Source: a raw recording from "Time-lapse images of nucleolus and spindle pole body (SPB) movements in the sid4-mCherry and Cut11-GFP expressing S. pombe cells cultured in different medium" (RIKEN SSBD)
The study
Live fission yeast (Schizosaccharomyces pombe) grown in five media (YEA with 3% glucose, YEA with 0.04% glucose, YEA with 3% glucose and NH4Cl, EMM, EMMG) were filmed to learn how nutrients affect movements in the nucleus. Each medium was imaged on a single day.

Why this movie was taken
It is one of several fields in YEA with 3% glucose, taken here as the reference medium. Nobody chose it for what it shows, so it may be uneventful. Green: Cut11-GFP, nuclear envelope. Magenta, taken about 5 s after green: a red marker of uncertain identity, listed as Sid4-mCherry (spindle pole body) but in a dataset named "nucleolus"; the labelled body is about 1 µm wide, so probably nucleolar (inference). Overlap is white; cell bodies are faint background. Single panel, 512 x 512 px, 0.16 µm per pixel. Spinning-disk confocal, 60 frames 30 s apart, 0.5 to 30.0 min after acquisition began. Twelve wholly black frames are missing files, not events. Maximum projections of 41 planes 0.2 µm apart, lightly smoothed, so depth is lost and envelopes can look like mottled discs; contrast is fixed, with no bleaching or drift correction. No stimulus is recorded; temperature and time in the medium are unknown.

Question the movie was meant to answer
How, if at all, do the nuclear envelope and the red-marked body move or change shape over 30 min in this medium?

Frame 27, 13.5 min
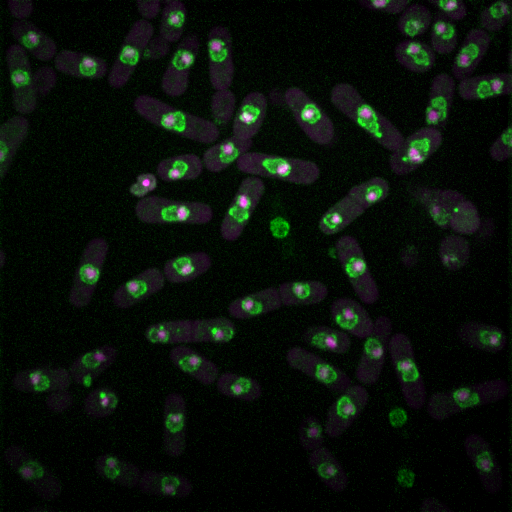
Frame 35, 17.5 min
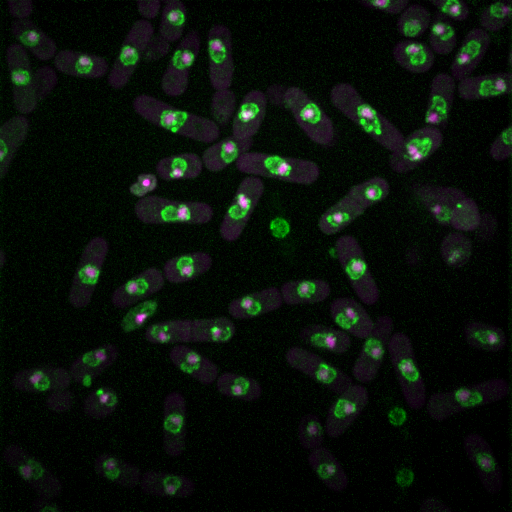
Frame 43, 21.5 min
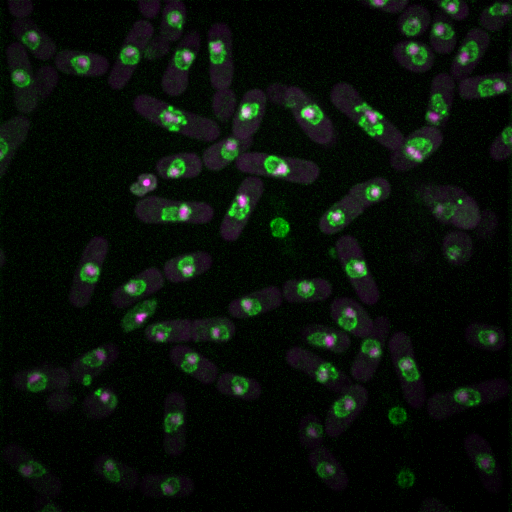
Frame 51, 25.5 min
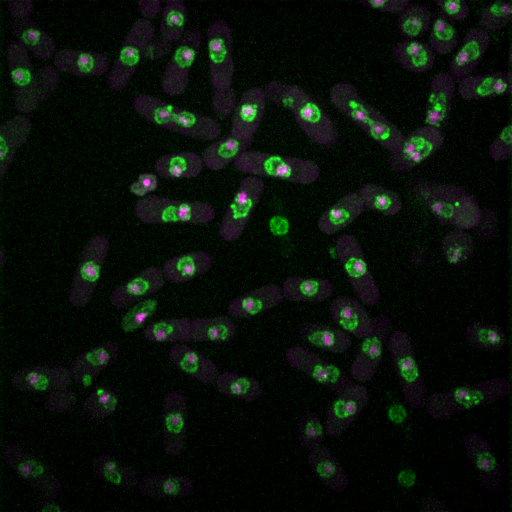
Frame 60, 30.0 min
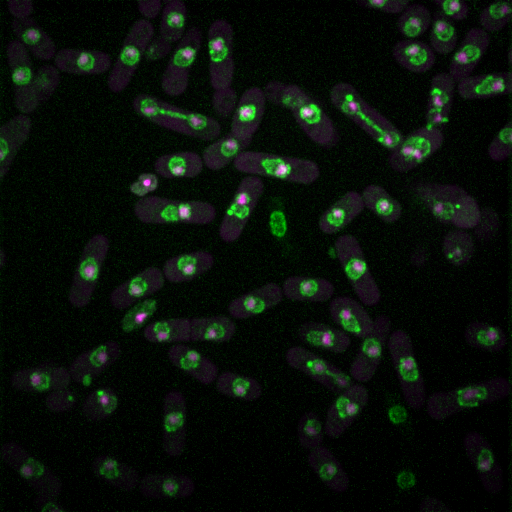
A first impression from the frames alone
The envelope gathers many Cut11 beads minutes before anaphase, and the beads thin as the nucleus stretches. Seen: one nucleus has a row of beads from 16.5 min and coarse patches by 21.5 min. A second gains beads around its rim. Both become dumbbells by 25.5 min, when most of the coarse patches have thinned. Known: Cut11 gathers at spindle poles in mitosis, but that allows only about two spots, and the fission yeast envelope expands during closed mitosis. Inference: the beads could be folded or blebbed reserve membrane made before the spindle uses it, or clustered pores later dispersed. Light stress that happens to coincide with mitosis is also possible. The notes report similar beading in two other fields in this medium.

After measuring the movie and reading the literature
Extra envelope beads in some dividing yeast nuclei
In about the ten minutes before a fission yeast nucleus stretches to divide, bright spots of the envelope protein Cut11 usually increase; 10 of 15 nuclei averaged no more than about the two spots that spindle poles can explain, and 5 of 15, mostly longer nuclei in one medium, clearly had more.

The cause could not be tested: no usable spindle-pole, membrane or second-pore marker exists here, light dose was not varied, and raw planes are unavailable.

What is seen is real but narrower than first described. Fission yeast divides its nucleus inside an intact envelope. In the two named nuclei, a mottled envelope gains several bright Cut11 beads and lobes from about 16 min, then becomes a dumbbell from about 23 to 25 min. Strict counts are 3.8 and 3.0 in the last 8 minutes, against about 0.5 in non-dividing nuclei in the same frames. Across 15 divisions in five movies, dividers exceed the non-divider mean in 14, and the average rises from about 0.7 to 2.3 over roughly the last 10 minutes. The contrast survives four threshold pairs.

Ten of those 15 average about 2.5 beads or fewer, which recruitment of Cut11 to two spindle poles can explain; two nuclei step cleanly from zero to two. Five of 15 clearly exceed two, or 3 of 13 once the nuclei chosen for their beads are removed. All five are in 3% glucose medium, in three fields, but only two divisions were scored elsewhere.

Several measurements go against a membrane reserve that forms before division and is then used. One divider shows no rise and another scores below its controls. Two score below large non-dividers. Five of 110 non-dividers sustain 2.5 or more beads, and my control set, limited by length, left out at least one heavily beaded undivided nucleus. One divider is beaded throughout. Thinning is weak, from 2.34 to 1.98, and two beaded dividers do not thin.

The extra beads go with longer nuclei, a post hoc correlation in 13 divisions. One bead in one nucleus looks like a stalked ring. Beads rise before projected area grows. These favour folds of slack envelope, at about even odds, over clustered pores. Maximum projection can brighten edge-on or overlapping envelope and could mimic the ring; most bright beads are clipped, so summed signal is not total protein. Projection alone does not readily explain the link to division, though pre-division lobing may add to it.

The record has no paper. The nearest opened paper, PMC8967992, reports pore clustering that worsens before division in nem1 mutants and gathers at poles in nup132 mutants. PMC2953530 reports Cut11-marked ruffling when the spindle cannot elongate. What is left as new is small: beads in excess of two in 5 of 15 divisions of cells with no stated envelope mutation. Strain background, temperature and health are unknown.

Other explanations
Clustered pores without folds (about 30%): published clusters worsen toward division or join poles in mutants. For: bead size, weak thinning. Against: the one ring is wider than published 200-300 nm rings. Cannot be separated with one label.
Deformation by chromosomes or microtubules (about 10%, can combine): bright foci lie away from the red body (34% of 364 on its side, against 57% of 967 faint foci), but pole recruitment predicts this too, and foci are pooled, not independent.
Light or mounting stress, delayed mitosis or strain defect (about 10%; not tested by varying dose): non-dividers do not show a consistent rise during imaging: 0.63 to 0.54, 0.65 to 0.55, 0.89 to 0.83, 1.53 to 0.17, 0.62 to 0.08, but 0.57 to 0.74 in field13. That disfavours simple accumulation only; stress specific to mitotic nuclei remains possible.
Projection: overlap of upper and lower envelope, or envelope seen edge-on, can make bright spots and could turn adjacent beads plus a tether into an apparent ring. It makes the control mottle. It does not readily explain a count tied to coming division in 14 of 15, but lobing before division could itself add edge-on spots. Raw planes were not available.

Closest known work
PMC8967992 (passages opened; Varberg 2022), the nearest: in nem1-deletion cells pore clustering became more severe as nuclei prepared to divide, and clusters went to the anaphase bridge with excess membrane; in nup132-deletion cells clusters coalesced at spindle poles in mitosis; small ring clusters occurred rarely in wild type. It cites Zhang and Oliferenko 2014 for clusters in tts1-deletion cells during mitotic envelope expansion (not found). Caption of Fig 3E-F suggests the time-lapse. Differs: mutants, other nucleoporins. Left as new: only counts of Cut11 beads in excess of two in 5 of 15 divisions of cells with no stated envelope mutation.
PMC2953530 (passages opened; Castagnetti 2010): Cut11-GFP envelopes ruffle in mitosis without spindle elongation; authors suggest rapid membrane redistribution, normally stretched out by the spindle. Differs: ruffling was most obvious after Cut11 left the poles.
PMC4728079 (passages opened; Makarova 2016): wild-type envelope area grows about 33% in mitosis; flares in lipin-pathway mutants.
PMC7619396 (passages opened; Foo 2023): lipid source of expansion; no bead description in passages read.
PMC1993828 and PMC5981266 (not opened): nuclear mechanics; pole insertion review.

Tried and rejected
Loose bead count: controls score about 3 from mottle. Top-5% brightness: weak rise (1.7-1.8 to about 2.0), affected by clipping. Bead count against median brightness or summed green: no clear correlation (rho -0.03 and 0.35 in YEA). Simple exposure accumulation: no consistent rise in non-dividers. Red channel as a pole marker: broad body that splits with the nucleus, no separate dots seen.
Not run: a control set without the 6.5-micrometre length limit; well-powered size matching; blinded scoring; raw-plane check. Divisions were listed by eye from length tracks, not blind to beads. Onset is uncertain for f13 (441,27), which buckles before stretching; tracks merged with neighbours were left out, and main (437,108), beaded without a clear split by the end, and f11 (436,28), at the edge, were not scored. 'Non-divider' means undivided within the movie only. Field10 and NH4Cl field2 were not opened (limit of 5).

